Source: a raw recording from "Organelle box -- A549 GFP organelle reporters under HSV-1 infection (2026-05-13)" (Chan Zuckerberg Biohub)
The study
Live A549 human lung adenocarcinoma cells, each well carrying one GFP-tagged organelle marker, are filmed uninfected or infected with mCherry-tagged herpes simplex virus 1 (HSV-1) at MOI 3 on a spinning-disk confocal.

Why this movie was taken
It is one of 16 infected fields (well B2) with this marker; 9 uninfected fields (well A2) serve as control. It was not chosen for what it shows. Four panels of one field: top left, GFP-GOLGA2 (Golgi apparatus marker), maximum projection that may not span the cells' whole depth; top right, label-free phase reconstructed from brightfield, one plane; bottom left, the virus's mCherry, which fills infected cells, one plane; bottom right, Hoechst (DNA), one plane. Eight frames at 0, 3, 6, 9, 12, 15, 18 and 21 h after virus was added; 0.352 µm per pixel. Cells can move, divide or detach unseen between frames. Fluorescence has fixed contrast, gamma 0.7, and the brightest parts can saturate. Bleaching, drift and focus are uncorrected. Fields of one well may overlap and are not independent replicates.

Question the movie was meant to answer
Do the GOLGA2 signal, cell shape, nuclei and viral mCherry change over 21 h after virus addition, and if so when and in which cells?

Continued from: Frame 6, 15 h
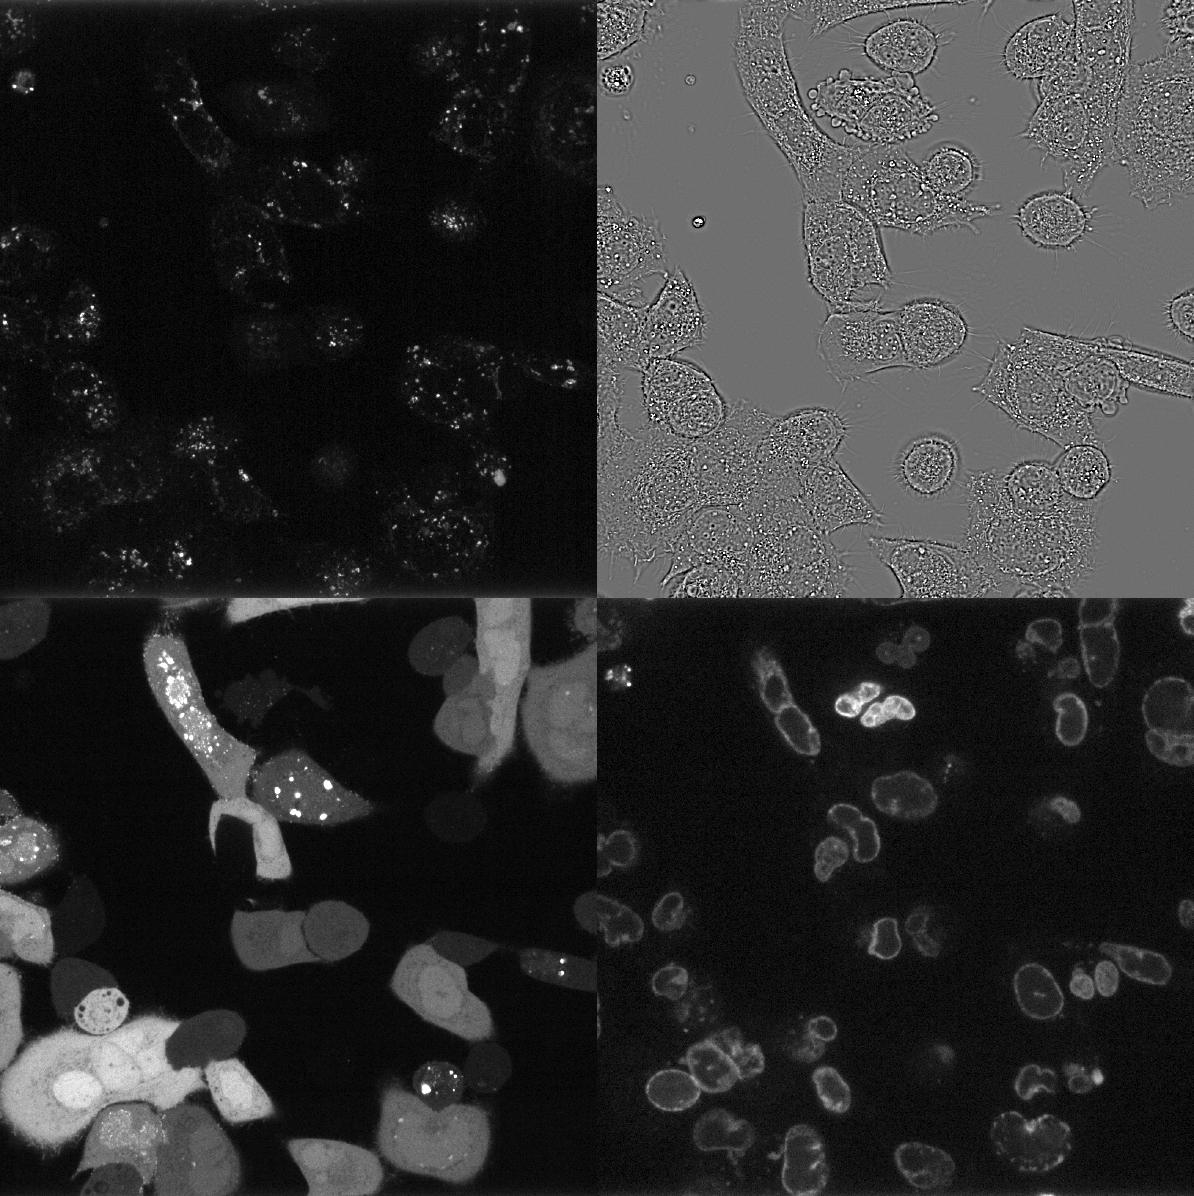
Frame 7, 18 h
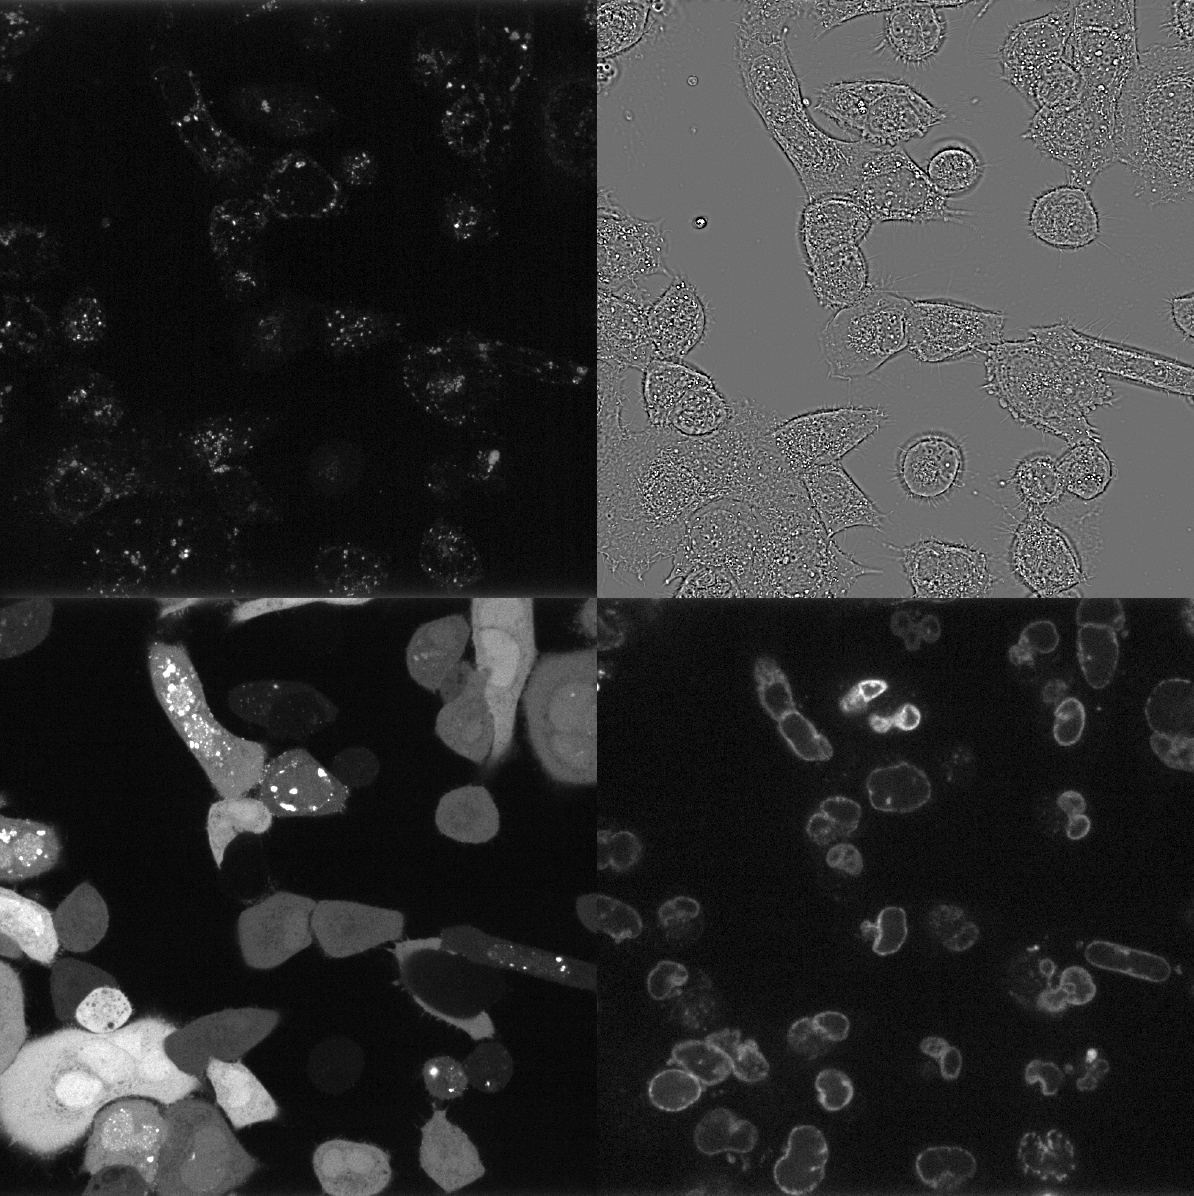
Viral expression is still recruiting late cells: a spiky round cell barely detectable at 15 h is now clearly mCherry-positive, with rim-stained, lobed chromatin and a looser Golgi. Because it was rounded beforehand, it again suggests that rounding can precede strong reporter signal.

Rounding is also reversible. The partner of the wedge-shaped cell and the dim cell beside the broad multinucleate one have both re-spread while positive. The blebbed pair with very bright DNA has smoothed too, its nuclei now more openly hollow, and the formerly dark partner is turning faintly positive. Blebbing there was therefore not a sign of imminent death.

One bright cell seems to have lost mCherry, but a dark neighbour, probably the blebbed one beside it, has spread across it. Infected cytoplasm persists as a sharp-edged crescent, so displacement from the plane is likelier than lost expression, and fusion is unlikely.

The cell with beaded rim chromatin has retracted to less than half its spread area, from about 880 to 390 µm² in the imaged plane, leaving fibres. Its DNA is now broken into patches and its GOLGA2 puncta drawn inward, a cytopathic retraction whose outcome is not yet clear.

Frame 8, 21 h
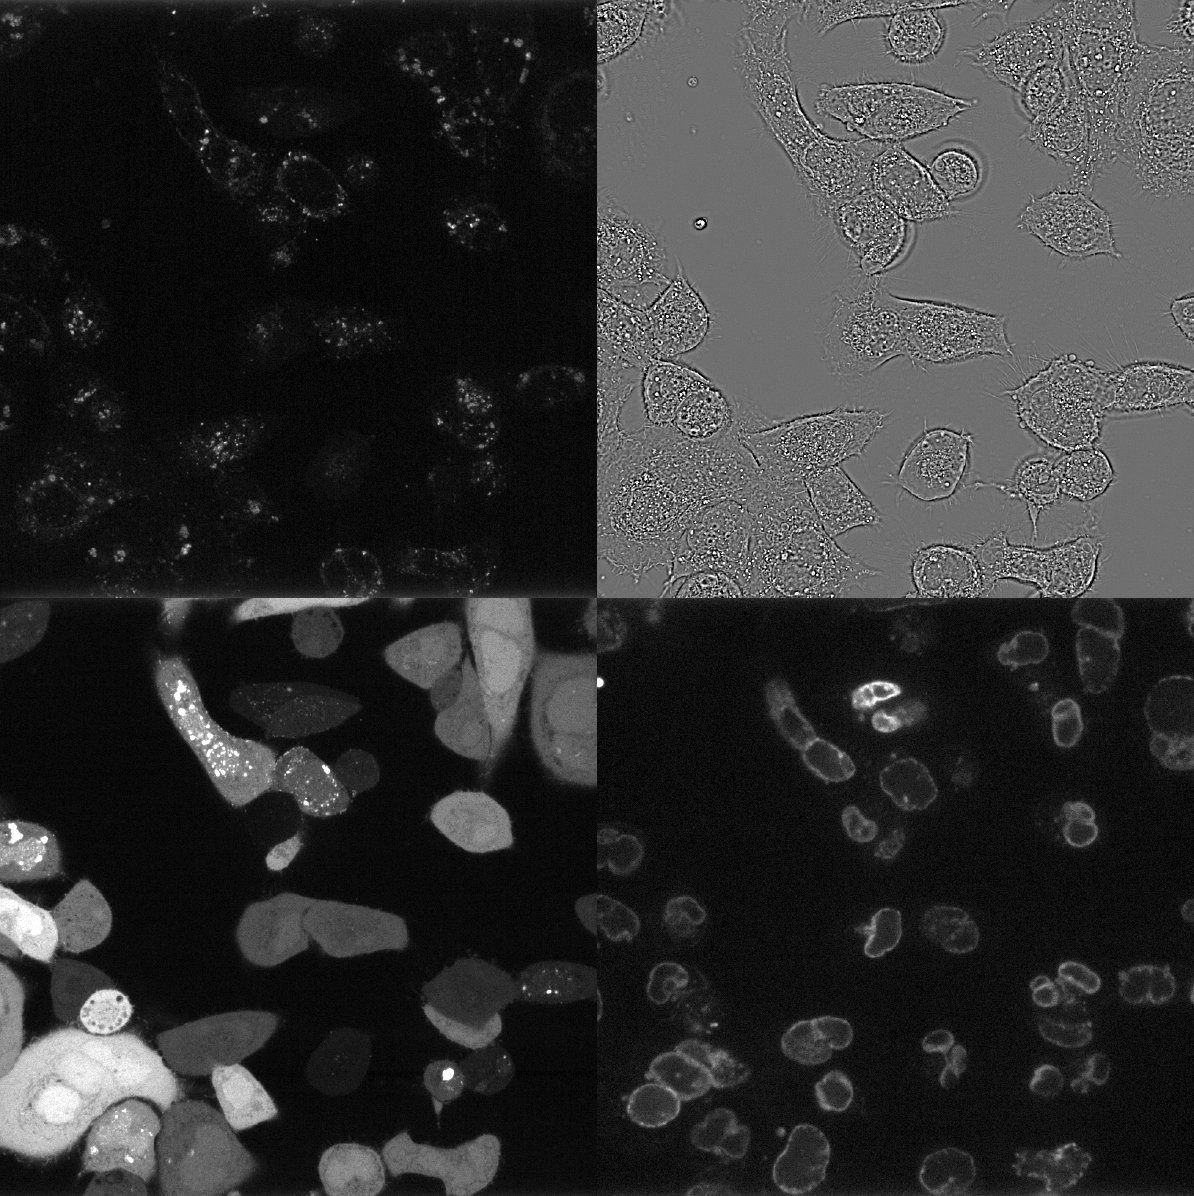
Late-starting infections are still becoming visible at 21 h. The spiky round cell at the top, dark at 18 h, is now mCherry-positive and contains small vacuoles, and the late partner in the bright-DNA pair now outshines the first. The dark cell that spread over an infected neighbour is faintly positive too. Its border with the shrinking bright crescent stays sharp, so its own late viral expression is likelier than fusion, though overlap could add some signal.

Adhesion remains dynamic in infected cells. An isolated round cell has brightened and flattened into a polygon, and the retracted cell with broken rim chromatin has partly spread again, to roughly 540 µm² within the field, although its DNA remains patchy.

The bright vacuolated cell still holds vacuoles but keeps its mCherry, suggesting its plasma membrane still holds protein. GOLGA2 remains punctate in most positive cells, including re-spread ones, so regaining shape does not rebuild a compact Golgi. Uninfected fields keep mostly compact or ribbon-like Golgi at 21 h, so the dispersal goes with infection rather than with time in culture or imaging.

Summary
A549 cells normally hold their Golgi together beside the nucleus using matrix proteins such as GOLGA2 and microtubule transport. HSV-1 makes its DNA in the nucleus and needs host membranes to traffic and envelop new particles. At 0 h the cells formed flat sheets, most had compact Golgi clusters, and viral mCherry was absent; at 3 h one rounded cell was faintly positive. By 6 h about a quarter of nuclei lay in mCherry-positive cells. Many of these were hollow and rim-stained, probably because replication compartments displaced chromatin, and GOLGA2 was loosened or scattered. The sheet was also opening as cells narrowed and rounded. From 9 to 15 h expression strengthened and spread, nuclear mCherry often exceeded cytoplasmic signal, and scattered Golgi became common. Late cells were still turning positive at 18 and 21 h, when nearly every cell had at least faint signal. Several rounded or retracted cells re-spread, but their GOLGA2 stayed punctate. Infected cells probably fused with neighbours: two two-nucleus cells appeared by 6 h and one with three nuclei by 9 h, each where separate cells had been. Clear death was rare, and its earliest case preceded visible infection.

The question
Largely answered. All four readouts changed. Viral mCherry was barely detectable in one cell at 3 h, clear by 6 h and in about three quarters of cells by 12 h, although individual cells started as late as 21 h. Hollow nuclei and GOLGA2 dispersal were first clear in mCherry-positive cells at 6 h, while most dark neighbours kept compact Golgi. Large clusters (over about 12 µm²) held 93% of bright GOLGA2 area at 0 h, 64% at 6 h, 16% at 12 h and almost none by 21 h; a second infected field behaved alike. About half the nuclei scored hollow from 12 h. Rounding matched mCherry poorly, often preceding it and sometimes reversing. Three uninfected fields showed no mCherry, 0 to 9% hollow nuclei, 63 to 85% of GOLGA2 area still in large clusters at 21 h, and sheets that stayed flat and gained nuclei, so the changes go with infection. Which viral step causes each is open; the controls are one other well and three-hour gaps blur event order. Total GOLGA2 signal fell by about 58% here, against changes of +23% to -24% in controls, so bleaching alone is unlikely to explain the dimming, but focus and cell height could contribute. The 0, 6, 12 and 21 h frames show this best.

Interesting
1. Rounding often precedes visible mCherry and later reverses: the partner of the wedge-shaped cell is round and faint at 12 h, and spread and positive by 21 h. Early infection may weaken adhesion temporarily. The sequence is clear, the cause uncertain. Filming every 10 minutes with an immediate-early reporter, beside mock-infected cells, would test it.

2. Golgi shape and cell shape uncouple: re-spread cells keep punctate GOLGA2. Infection may lastingly disrupt Golgi linking or microtubule positioning; in Vero cells the viral protein ICP0 dismantles microtubules (PMC2882321). I am moderately confident. Co-imaging microtubules and a trans-Golgi marker, and adding a viral DNA polymerase inhibitor, would show whether stacks separate and whether this needs late infection.

3. A few cells, including the elongated sheet-edge cell, accumulate large mCherry puncta, while equally bright neighbours stay diffuse. These could be lysosomal deposits or reporter aggregates. The puncta are clear, their identity a guess. LysoTracker, LC3 and capsid staining, plus cells expressing mCherry alone, would separate these possibilities.

